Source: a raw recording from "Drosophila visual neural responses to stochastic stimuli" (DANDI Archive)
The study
The authors image neurons of the motion-detection circuit in the optic lobe of living fruit flies during visual stimulation. They alter ion channel expression in single cell types to ask how the timing of excitatory and inhibitory inputs relates to the speed tuning of motion detection. Mi1 is one of the excitatory inputs to the direction-selective T4 cells, which respond to light edges.

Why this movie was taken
It is one recording of many, from a control female with no manipulation listed (Mi1_GC6f); other recordings come from flies with altered potassium channels in Mi1. Mi1 neurons carry GCaMP6f, brighter when calcium rises, imaged by two-photon microscopy (930 nm). One fluorescence panel. The clip is an excerpt, 0 to 59.69 s, 195 frames about 0.31 s apart, each the average of 4 raw frames, so faster changes are blurred. Times assume 13 Hz (the series header says 3 Hz, taken to be an error). Visual stimuli were used, but what was shown during this clip and when is not stored. Horizontal stripes or uniform flicker are probably stray stimulus light. Frames appear already motion-corrected, which can leave black margins and jumps; bleaching is uncorrected. Contrast is fixed, with 1 px smoothing. Scale is not recorded; the picture may be rotated or mirrored. The clip was not chosen for its content and may be uneventful.

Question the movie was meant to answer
How does calcium in Mi1 neurons of a control fly change over time during a visual stimulation session, and where in the field?

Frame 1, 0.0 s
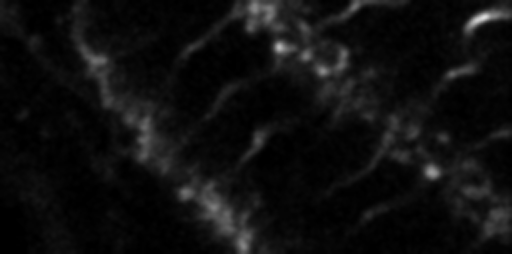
Mi1 neurons carry the ON signal of the fly's motion circuit through the medulla, one cell per visual column. From other work, their somata lie in the medulla cortex, their dendrites branch in M1 and M5, and their axons end in M9 and M10 (PMC5991427), where they are putatively cholinergic and excite T4 (PMC5435463). Glutamate at Mi1 dendrites falls when light increases, as expected if L1 releases less, and Mi1 calcium rises. Glutamate- and GABA-gated inhibition both shape that inversion, and ON responses survive loss of the glutamate channel GluClα from Mi1 alone (PMC6845231), so L1 is not the only route. The recording asks how that calcium varies over time in a control fly, whose normal potassium channels probably help set the response timing.

Here the Mi1 arbors form two roughly parallel bands joined by thin, spaced neurites, the columnar processes cut lengthwise. Beyond the more continuous band lie only faint fibres and dim rounded profiles, probably cell-body fibres and somata in the cortex, whereas thicker neurites run on beyond the clumpier band. The continuous band is therefore probably M1 and the clumpier one M5, with the M9/10 terminals outside the field, though the layers are not labelled.

GCaMP6f is uneven: a few compact varicosities, a ring-shaped profile and one neurite segment outshine the dim arbors. One frame cannot separate calcium from indicator expression, process thickness or focus, so this serves as a reference state, not proof of rest or activity.

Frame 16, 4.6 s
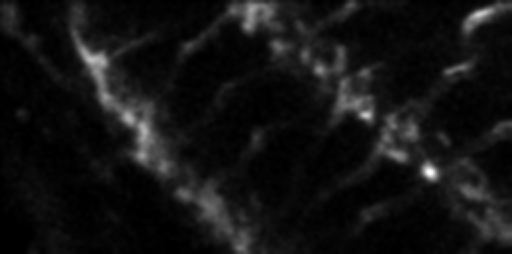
Some Mi1 neurons are probably raising their calcium while neighbours stay low, as expected if each column follows light at its own point in visual space. The arbors first dim slightly, reaching their lowest near 2.5 s. One stretch of the putative M1 band then brightens from about 2.8 s and has roughly doubled by 4.0 s, along with a thin neurite joining it. On the putative M5 band, two clusters beyond the ring climb from 3.7 s and are clearest at 4.6 s; a compact varicosity farther toward the far end jumps at 4.0 s. These probably belong to other columns. The far end of the M1 band rises little.

The likely cause is local brightening, which would relieve Mi1 of inhibition and let it depolarize. Without the stimulus record, this remains a guess.

Patchy, staggered changes argue against bleaching or a global light change. By 4.6 s the ring and several neurites look different, so a focus shift may contribute, but the M1 stretch, the varicosity and both clusters had already brightened by 4.3 s while shapes were still stable, favouring calcium there.

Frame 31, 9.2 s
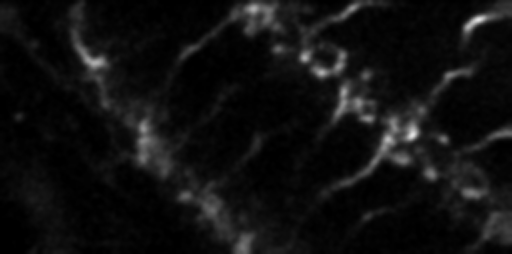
Calcium is probably falling in one group of Mi1 columns while it rises in others. The putative M1 stretch that lit up earlier peaks near 5.5 s, drops sharply by 6.2 s and, after a brief partial recovery, fades more slowly, leaving its connecting arbor dim by 9.2 s. The compact varicosity on the M5 band stays bright until about 6.5 s, then is much dimmer by 7.7 s. From 7.7 s a neighbouring M5 cluster brightens together with the neurite it sends toward M1, as expected if depolarization raises calcium along one cell; the ring also brightens by 8.6–9.2 s.

Local dimming could restore inhibition and hyperpolarize the fading columns, with potassium conductances helping, while newly lit columns are released from it. This is a guess without the stimulus record.

Doubled neurites at 6.8 s show brain movement, so that frame is unreliable. The ring's return at 5.5 s suggests its altered look at 4.6 s was also movement, whereas the opposite changes between the similarly shaped 5.5 and 9.2 s arbors favour calcium.

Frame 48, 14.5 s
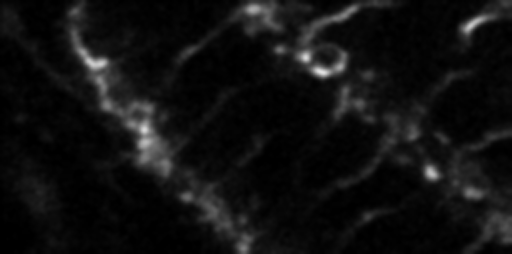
Calcium is probably shifting between Mi1 columns again, this time through the cell that forms the ring on the putative M5 band. The ring, its adjoining varicosity and the neurite running away from M1, probably its axon toward M9/10, brighten together by 11.1 s to about twice their 9.2 s level. A rounded profile in the cortex beyond the M1 band brightens with them; it is probably this cell's soma, which supports depolarization of one whole neuron. The ring is still strong at 12.6 s, weaker by 13.5 s and above its 9.2 s level at 14.5 s. The neighbouring M5 cluster and its neurite, bright at 9.2 s, hold fairly steady to about 13 s, then fall sharply and are dim by 14.5 s. The compact varicosity farther along is at its lowest near 10.2 s and recovers afterwards. Meanwhile the M1 stretch brightens between 13.5 and 14.5 s, so a second rise may be starting there.

Shifting local light could produce these opposite changes, but the stimulus is unknown. Many arbors dim together at 10.2 and 13.5 s, so focus or movement probably exaggerates some swings; it less easily explains a distant soma rising with the ring, or the compact varicosity recovering while the cluster falls.

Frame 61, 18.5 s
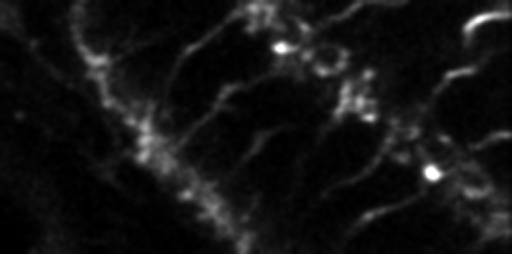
Calcium is probably falling in the ring-forming Mi1 cell while it rises in its neighbours on the putative M5 band. The ring and its adjoining varicosity are strong until about 15.4 s, drop by 16.0 s and stay low. A separate varicosity just beyond them, toward the curved M1 end, roughly triples from 16.3 to 18.5 s, as a neurite running from near it to M1 brightens; the two probably belong to one depolarizing cell. The compact varicosity near the far end of M5 doubles between 16.9 and 18.5 s, and its neurite toward M1 brightens too. The M5 cluster on the ring's far-end side flares at 15.1 s, sinks by 16.6 s and recovers by 18.5 s. The M1 rise suspected earlier was brief, peaking at 14.8 s and, after a partial recovery at 17.2 s, lower by 18.5 s.

Column-specific changes in inhibition could explain this, though the stimulus is unknown. Focus may contribute: the axon loses its visible link to the ring, and a second ring-like profile emerges farther along. The two varicosities climbing beside a dim ring, each with its own neurite, still favour calcium.

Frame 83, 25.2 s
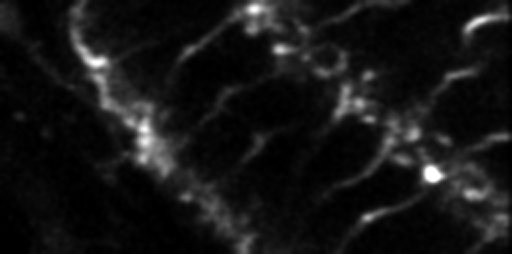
Calcium is probably passing from one Mi1 column to its neighbour. The varicosity beside the ring on the putative M5 band, on the side toward the curved M1 end, and the neurite near it stay bright through 22.5 s, then both dim from 22.8 s; falling together as they rose supports their belonging to one cell. As they fade, the next M5 cluster toward that end and its neurite brighten, and the M1 stretch that neurite heads toward climbs. M1 is low until 22.5 s; its curved end surges between 23.1 and 24.0 s, and the adjoining clump is brightest at 25.2 s, while the band's far end stays dim. The M5 cluster on the ring's far-end side remains bright to 24.0 s, then falls.

The compact varicosity farther along M5 does not take part in the handover. It stays near the top of the display range throughout, so its peak cannot be measured, but its neurite toward M1 roughly doubles to a maximum near 23.1 s, which points to a long calcium rise in that cell.

Inhibition lifting in one column as it returns in another could produce this handover, perhaps from a moving or flickering pattern, but the stimulus is unknown. Blurring at 20.6 s indicates a focus shift, yet M1 was still dim once sharp again at 21.8 s, which favours a later calcium rise.

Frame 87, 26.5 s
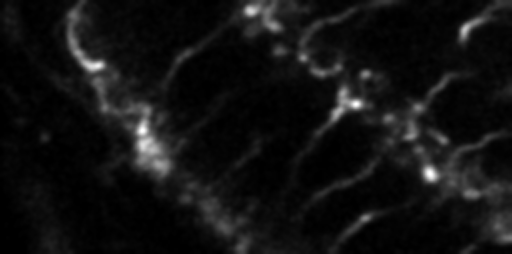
Calcium is probably falling in the Mi1 column that had just taken over the response. The curved end of the putative M1 band and the M5 cluster that rose just before it both fade from 25.2 to 25.8 s while their shapes hold. The adjoining M1 clump stays fairly bright, so the arbors there are not all declining together. Returning inhibition, with potassium currents helping repolarization, could end such a rise, though the stimulus remains unknown.

The abrupt changes at 26.5 s are better explained by the brain moving to a slightly different plane: within one frame, arbors change shape throughout the field, some neurites fade and others appear. The compact varicosity's shrinkage and the curved end's rebrightening therefore cannot be read as calcium. The new plane shows the ring-forming arbor continuous with the neurite leading away from M1, supporting the earlier view that they are one cell and that their lost link was a focus effect. The M5 cluster on the ring's far-end side now visibly sends a neurite toward M1.

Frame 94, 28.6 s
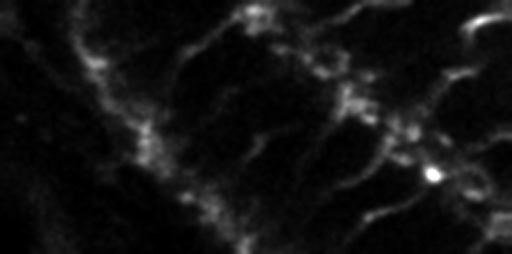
Calcium is probably falling, with brief rebounds, in the Mi1 arbors of the putative M1 band. The curved end is strongest at 26.8 s, halves by 27.1 s while keeping much the same shape, recovers most of the way at 27.7 s and is low again by 28.3–28.6 s. The adjoining clump holds until 27.7 s and then fades. Returning inhibition, with potassium currents repolarizing the cells, could end these rises, but the stimulus is unknown.

The M5 cluster earlier paired with the M1 rise, and its neurite, are brighter at 27.7–28.0 s, overlapping the curved end's rebound but outlasting it, so their belonging to one column remains uncertain.

The ring closes again and loses its outward link by 27.7 s, and the arbors regain the shapes they had at 25.8 s, so the imaging plane has largely returned. That return probably accounts for much else: the compact varicosity and the second arbor beyond the ring only regain their levels from before the shift, and the first arbor loses its visible neurite toward M1. That first arbor dips until 28.3 s but is back by 28.6 s, so it is not a lasting fall. Doubled neurites make 28.3 s unreliable.

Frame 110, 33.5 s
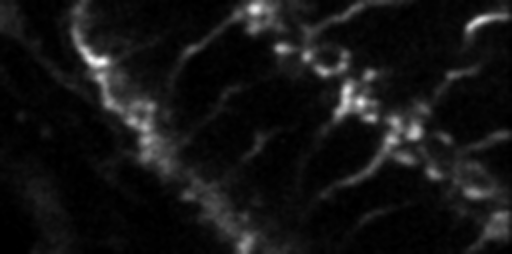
Calcium is probably falling in one Mi1 cell on the putative M5 band while rises start in other columns. The compact varicosity stays bright until about 29.8 s, then dims unevenly to a faint remnant at 33.5 s. The neurite running from near it toward M1 fades alongside it, which suggests one repolarizing cell, while the two arbors between it and the ring brighten, the nearer one with its neurite most clearly at 32.0 s. The varicosity on the ring's other side, toward the curved M1 end, also climbs by 33.2 s.

In M1, the decline continues to about 30.2 s. The curved end then climbs, jumps between 32.3 and 32.9 s and stays near that level to 33.5 s; the adjoining stretch follows only from about 33.2 s, and the far end barely changes. This repeated, local rise fits renewed release from inhibition, though the stimulus is unknown.

Blurring at 31.1 s shows movement, but shapes are well matched from 32.6 to 33.5 s, so focus explains little of the curved end's plateau or of the varicosity's final fading, favouring calcium in both.

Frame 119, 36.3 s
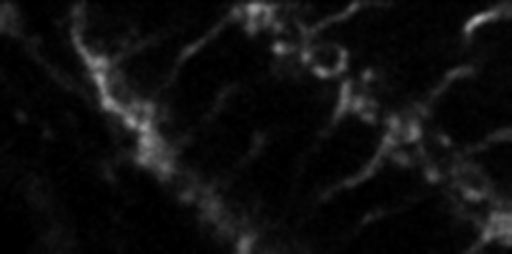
Calcium is probably falling in two adjacent Mi1 arbors on the putative M5 band, those next to the ring on the side toward the band's far end. Both clusters stay bright to about 34.5 s, slip through 35.1–35.7 s and are lowest at 36.3 s, with the thick neurite toward M1 dimming too. The ring changes less, and the arbor at the far end of M5 brightens from about 34.8 s and stays raised to 36.0 s, so the columns are not moving together. Returning inhibition and potassium-driven repolarization could explain the fall, although the stimulus is unknown.

In M1, the curved end falls by 33.8–34.2 s, then flares at 34.5 s and again at 35.7 s, and drops by 36.3 s; the adjoining clump peaks slightly later than the last flare, at 36.0 s, and also eases by 36.3 s. The rise that began before 33.5 s therefore did not last as a steady plateau.

The varicosities blur together and most arbors dim at 36.3 s, so movement or defocus probably exaggerates the last drop; the earlier M5 decline, beside a rising far arbor, still favours some local calcium change.

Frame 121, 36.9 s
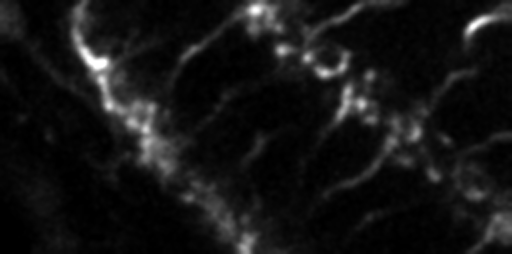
Calcium is probably rising again in the Mi1 arbor at the curved end of the putative M1 band. The swelling where a thin neurite joins it doubles within one frame at 36.6 s and is brighter still at 36.9 s, while the adjoining clump gains much less. Renewed relief from inhibition could depolarize this cell, though the stimulus is unknown. This is its second flare in about a second. GCaMP6f can follow changes that fast, but small movements through the plane could also make a thin process blink.

By 36.9 s the ring, the first M5 arbor on its far-end side, and the varicosity and cluster on its curved-end side also brighten, and their varicosities sharpen together, so refocusing probably explains much of this. It supports the earlier view that defocus exaggerated the drop at 36.3 s. The next M5 arbor recovers little and the far one does not change, so some column differences may remain. At 36.6 s most other arbors had gained far less than the curved end, which favours some calcium rise there.

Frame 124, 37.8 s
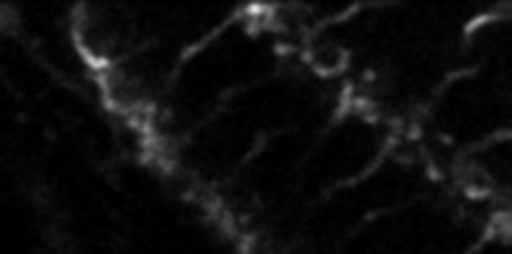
Calcium is probably falling again in Mi1 arbors along the putative M1 band, ending the second brief flare at its curved end. The joining swelling there drops by about a third within one frame at 37.2 s, holds at 37.5 s and is lower by 37.8 s, while keeping its bent shape. The adjoining clump also drops at once, recovers slightly and fades again. Such a fast fall could be within GCaMP6f's range and fits returning inhibition, with potassium currents repolarizing the cells, though the stimulus is unknown.

On M5, the ring and the two arbors on its far-end side weaken by 37.8 s. The cluster toward the curved M1 end and its neurite dip at 37.2 s and then partly recover, and the base of the second ring-like profile brightens from 37.5 s. These columns therefore do not share one response.

Nearly everything dips at 37.2 s, and the varicosities look softer at 37.8 s, so movement or defocus probably deepens the fall. The arbors that recover or brighten argue against bleaching as its main cause.

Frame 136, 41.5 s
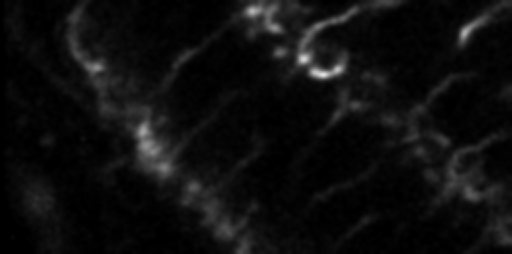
Calcium is probably rising in the ring-forming Mi1 cell while it falls in its neighbours on the putative M5 band. The ring, its adjoining varicosity and the axon leading away from M1 brighten together from about 38.5 s and stay bright through 40.9 s, at roughly twice their 37.8 s level, while the two arbors on the far-end side of the ring fade to less than half and the arbor at the band's far end dims from 38.8 s. Local relief from inhibition could depolarize this one cell as others repolarize, though the stimulus is unknown. The shapes hold until 40.9 s, so focus alone explains this poorly, and bleaching cannot explain the rise.

In M1, the curved end flares briefly at 38.2 s, when the adjoining clump does not, drops by 39.1 s, flares again at 40.3 s and falls by 40.6 s. The clump holds a modest level through both, so these are probably arbors of different columns.

At 41.5 s arbors change shape across the field, including the second ring, so the plane has probably shifted; the clump's sudden brightening and the ring's sharper outward link cannot be read as calcium alone.

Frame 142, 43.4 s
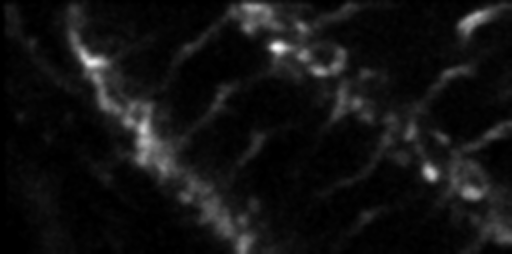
Calcium is probably rising in several Mi1 columns as the imaging plane settles back. The shifted view holds to 42.2 s and reverts over 42.5–42.8 s: the ring closes and loses its outward link, the second ring-like profile returns, and the compact varicosity farther along M5 reappears. The ring's dimming therefore cannot be read as repolarization alone, nor the M1 clump's fall by 42.8 s.

Two M5 rises outlast that reversal. The varicosity between the ring and the cluster on its curved-end side keeps brightening to 43.4 s, well above its level before the shift, and the neurite near it brightens too. The compact varicosity reappears at about its earlier level and then doubles by 43.4 s. Both probably reflect calcium in separate cells, beside a ring that stays weak.

In M1, the swelling at the curved end is modest through 43.1 s, then nearly doubles at 43.4 s while keeping its bent shape. The thin stretch leading to the adjoining clump, the clump itself and, less strongly, the band's far end also brighten, so part of that last step may be shared movement. Relief from inhibition could explain the local rises, though the stimulus is unknown and a single frame cannot show whether the M1 rise lasts.

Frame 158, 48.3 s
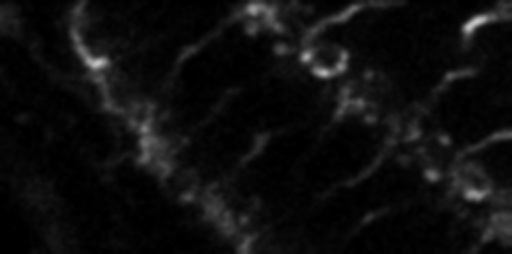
Calcium is probably falling in two Mi1 cells of the putative M5 band, one after the other. The varicosity between the ring and the cluster on its curved-end side falls from 44.3 s and is low by 44.9–45.5 s, and the neurite near it fades over the same period to a faint trace, which again suggests one repolarizing cell. The compact varicosity farther along stays bright to 45.5 s, then more than halves by 46.8 s. The ring, its adjoining varicosity and the axon leading away from M1 brighten modestly at 46.5–46.8 s, slip back at 47.1 s and climb again to 48.3 s.

In M1, the curved end keeps flickering: it dips at 44.9, 45.8 and 47.1 s and flares between, strongest at 46.5 s. By 48.3 s the clump and the thin stretch leading to it have fallen while the curved end is still moderately bright, supporting separate columns. Changing inhibition could cause this, though the stimulus is unknown.

The arbors blur at 45.8 s, so movement may contribute, and the ring's modest rise is the least certain change. But arbor shapes before and after, at 45.5 and 46.8 s, match closely, so the compact varicosity's loss is better explained by falling calcium than by a new plane.

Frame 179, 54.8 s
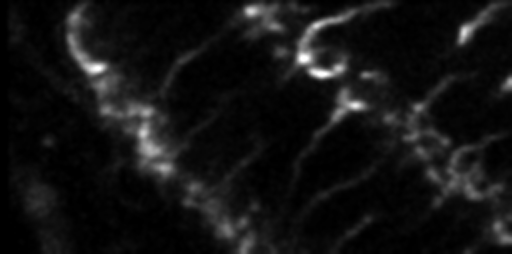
Calcium is probably rising in the ring-forming Mi1 cell of the putative M5 band. The ring, its adjoining varicosity and the axon leading away from M1 brighten together from about 49.5 s, reach almost twice their earlier level at 51.7–53.2 s and ease by 53.5 s. The rounded profile in the cortex, probably this cell's soma, brightens about fourfold with them, so soma, arbor and axon seem to depolarize as one neuron. Their shapes largely hold, which makes calcium more likely here than in the modest rise at 46.8 s.

A second column joins it. The far end of the M1 band and a neurite running toward it from M5 climb from about 49.5 s, are brightest near 52.5 s and fall by 53.8 s, probably as another cell. The curved M1 end behaves differently: it fades to a low at 50.5 s, then flares at 52.9–53.2 s to above its level of 48.3 s and is dim again by 53.8 s, while the adjoining clump stays low to 53.5 s. Relief from inhibition at different times in each column could explain this, though the stimulus is unknown.

From 54.2 to 54.8 s arbors change shape across the field: the second ring opens into branches, and the M5 arbor beside the first ring gains a visible neurite toward M1. The plane has probably shifted again, so the M1 brightening at 54.8 s cannot be read as calcium alone.

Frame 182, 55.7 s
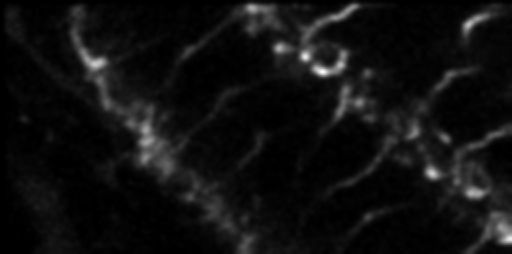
Calcium is probably rising in the Mi1 arbor at the far end of the putative M5 band while the imaging plane returns toward its earlier position. That arbor brightens step by step to 55.7 s, to about twice its brightness before the plane shifted, so the return alone does not explain it. The compact varicosity and the varicosity on the ring's curved-end side reappear together at 55.7 s, which may be mostly the plane.

Calcium may be falling in M1. The swelling at the curved end dims step by step to 55.4 s while keeping its bent shape, then partly recovers. The adjoining clump holds at 55.1 s and fades only afterwards, as its varicosities blur and rearrange. The curved end's decline could reflect returning inhibition in its column, though the stimulus is unknown; both losses are also expected if the M1 brightening at 54.8 s was partly a plane effect.

On M5, the second ring closes again and the arbor beside the first ring loses much of its neurite toward M1, so these changes cannot be read as calcium. The ring itself stays bright, although its adjoining varicosity loses about a third, so this cell's calcium probably remains raised or is only starting to ease.

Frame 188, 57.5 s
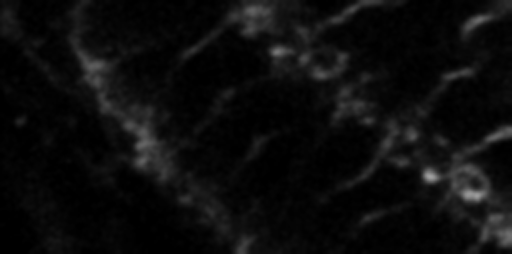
Calcium is probably falling in the ring-forming Mi1 cell, which had been raised since about 50 s. The ring and its adjoining varicosity are strong to 56.0 s, weaker at 56.9 s and lower again at 57.2 s, when their shapes still largely match those at 56.0 s. The soma-like profile in the cortex dims over the same period, which fits repolarization of the whole cell. The M5 arbor beside the ring fades with them, and the curved M1 end, the clump and the far end also decline. The second ring holds its brightness at 57.2 s and the compact varicosity gains by 57.5 s, so neither bleaching nor a uniform dimming explains everything. Returning inhibition, with potassium currents repolarizing these cells, could lower the calcium, though the stimulus is unknown.

Movement complicates the timing: the arbors blur at 56.6 s, so the M1 brightening then is unreliable as calcium. At 57.2–57.5 s much of the field dims together. By 57.5 s the ring loses its outward link, the neighbouring arbor loses its neurite toward M1 and the second ring becomes more complete, so a plane shift probably exaggerates the final drop. The far M5 arbor, bright to 56.3 s, weakens across that blur, so its fall is less certain.

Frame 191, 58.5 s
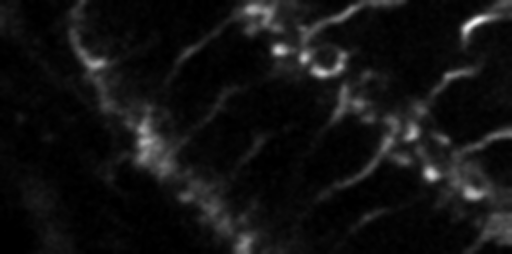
Calcium is probably rising in the Mi1 cell that forms the second M5 arbor beyond the ring, on the side toward the far end. That arbor and its thick neurite toward M1 brighten from 57.8 s and by 58.5 s stand at almost twice their level of 56.0 s, although the shapes at those two times match closely. The compact varicosity beside it and the varicosity on the ring's curved-end side also end above their 56.0 s level. Relief from inhibition in these columns could explain this, though the stimulus is unknown.

The ring-forming cell is bright again by 58.2 s, close to its 56.0 s level, so its calcium may still be raised; the decline reported at 57.5 s was therefore either brief or partly a focus effect.

Much of the sudden gain is the imaging plane shifting back. After blurring at 57.8 s, the ring regains its outward link, the M5 arbor beside it regains its neurite toward M1, and arbors sharpen across the field together, so the jump alone is not evidence of a shared calcium rise. Between 58.2 and 58.5 s the ring stays strong while the curved M1 end eases, which may reflect falling calcium there, but one small step cannot establish it.

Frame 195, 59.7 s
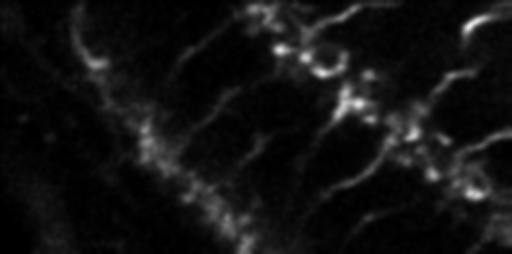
Calcium is probably rising in the Mi1 cell beside the ring on the putative M5 band, the side toward the band's far end. Its forked arbor and adjoining varicosities brighten from 58.8 s, hold through 59.1 s and climb again to 59.7 s, about twice their 58.5 s level, as the neurite they send toward M1 also becomes clearer. Signal rising through connected parts fits depolarization of one cell, perhaps as inhibition lifts in its column, though the stimulus is unknown.

Other columns do not follow. The ring-forming cell stays bright with little net change, the compact varicosity farther along M5 dims from 58.8 s, and the M1 clump fades to 59.4 s, recovering only partly by 59.7 s. The curved M1 end also falls to 59.4 s, which makes its slight easing at 58.5 s more credible as declining calcium.

The arbor's shape largely holds and it still brightens at 59.4 s as M1 softens, favouring calcium, although a small plane drift could contribute. The clip ends with Mi1 columns still changing separately.

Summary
Mi1 neurons relay light increases, one cell per visual column. From other work, their dendrites lie in M1 and M5 and their axons end in M9/10 (PMC5991427), where they excite T4. Light reduces glutamate at Mi1 dendrites, but glutamate- and GABA-gated inhibition both shape the ON response (PMC6845231), and GABAergic C2 feedback sharpens its timing (PMC13211874). Potassium conductances probably help end it.

In this control fly, calcium probably rose and fell separately in neighbouring columns. The two bands are probably M1 and M5, because rounded profiles beyond the continuous band behave like Mi1 somata: one follows the ring-forming cell, a fainter one the varicosity beside the ring. The ring cell was raised at about 10–15 s, 39–41 s and 50–56 s. The compact varicosity and its neurite had the longest rise, about 17 to 30 s, and a second at 43–46 s. The varicosity beside the ring was raised at 17–22.5 s, and the curved M1 end surged as it faded, by 24 s. The curved end flared briefly and repeatedly, including 5.5, 14.8, 24.0, 33, 36.9, 38.2, 40.3, 46.5 and 53.2 s. The far M1 end rose with its own neurite at 50–53 s. The first arbor beyond the ring rose at 58.8–59.7 s. Plane shifts at 26.5, 41.5 and 54.2–55.4 s, and blurs near 6.8, 28.3 and 57.5–57.8 s, altered arbors across the field.

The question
Partly answered. Calcium probably fluctuates locally: rises last several seconds in most M5 arbors, longer in the compact varicosity, and often under a second at the curved M1 end. Individual structures differ two- to threefold between frames in which the arbors have matching shapes, so focus alone does not explain them, although some of the fastest shared dips and peaks are probably movement. There is little overall bleaching. The columns are less synchronized here than in two other control clips of the dataset, where much of the field brightens together. Without stimulus times, I cannot say which changes are visual responses or measure response timing, and the M9/10 output to T4 is probably out of view.

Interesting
First, the curved M1 end flares repeatedly while the adjoining clump often does not. These may be dendrites of different columns receiving different light, or spontaneous activity. I am moderately sure they differ, but not why. Imaging in darkness and with local flashes, using sparsely labelled Mi1 cells in volumes, would test this.

Second, connected parts change together through the whole clip: the ring with its adjoining varicosity, axon and distant soma-like profile, the compact varicosity with its neurite, the varicosity beside the ring with its neurite, and the second arbor with its neurite. Calcium probably follows voltage spreading through each cell. Confidence is high for the ring cell and fairly good for the others. A calcium-insensitive second fluorophore would separate calcium from movement, and single-cell labelling would establish continuity and the layer assignment.

Third, two M5 arbors look ring-shaped, possibly wrapping unlabelled axons of the same column. The first ring recurs reliably; the second opens in some planes, so its closure may be partly optical, and the wrapping is a guess. Labelling column partners or comparing connectome reconstructions would test it.

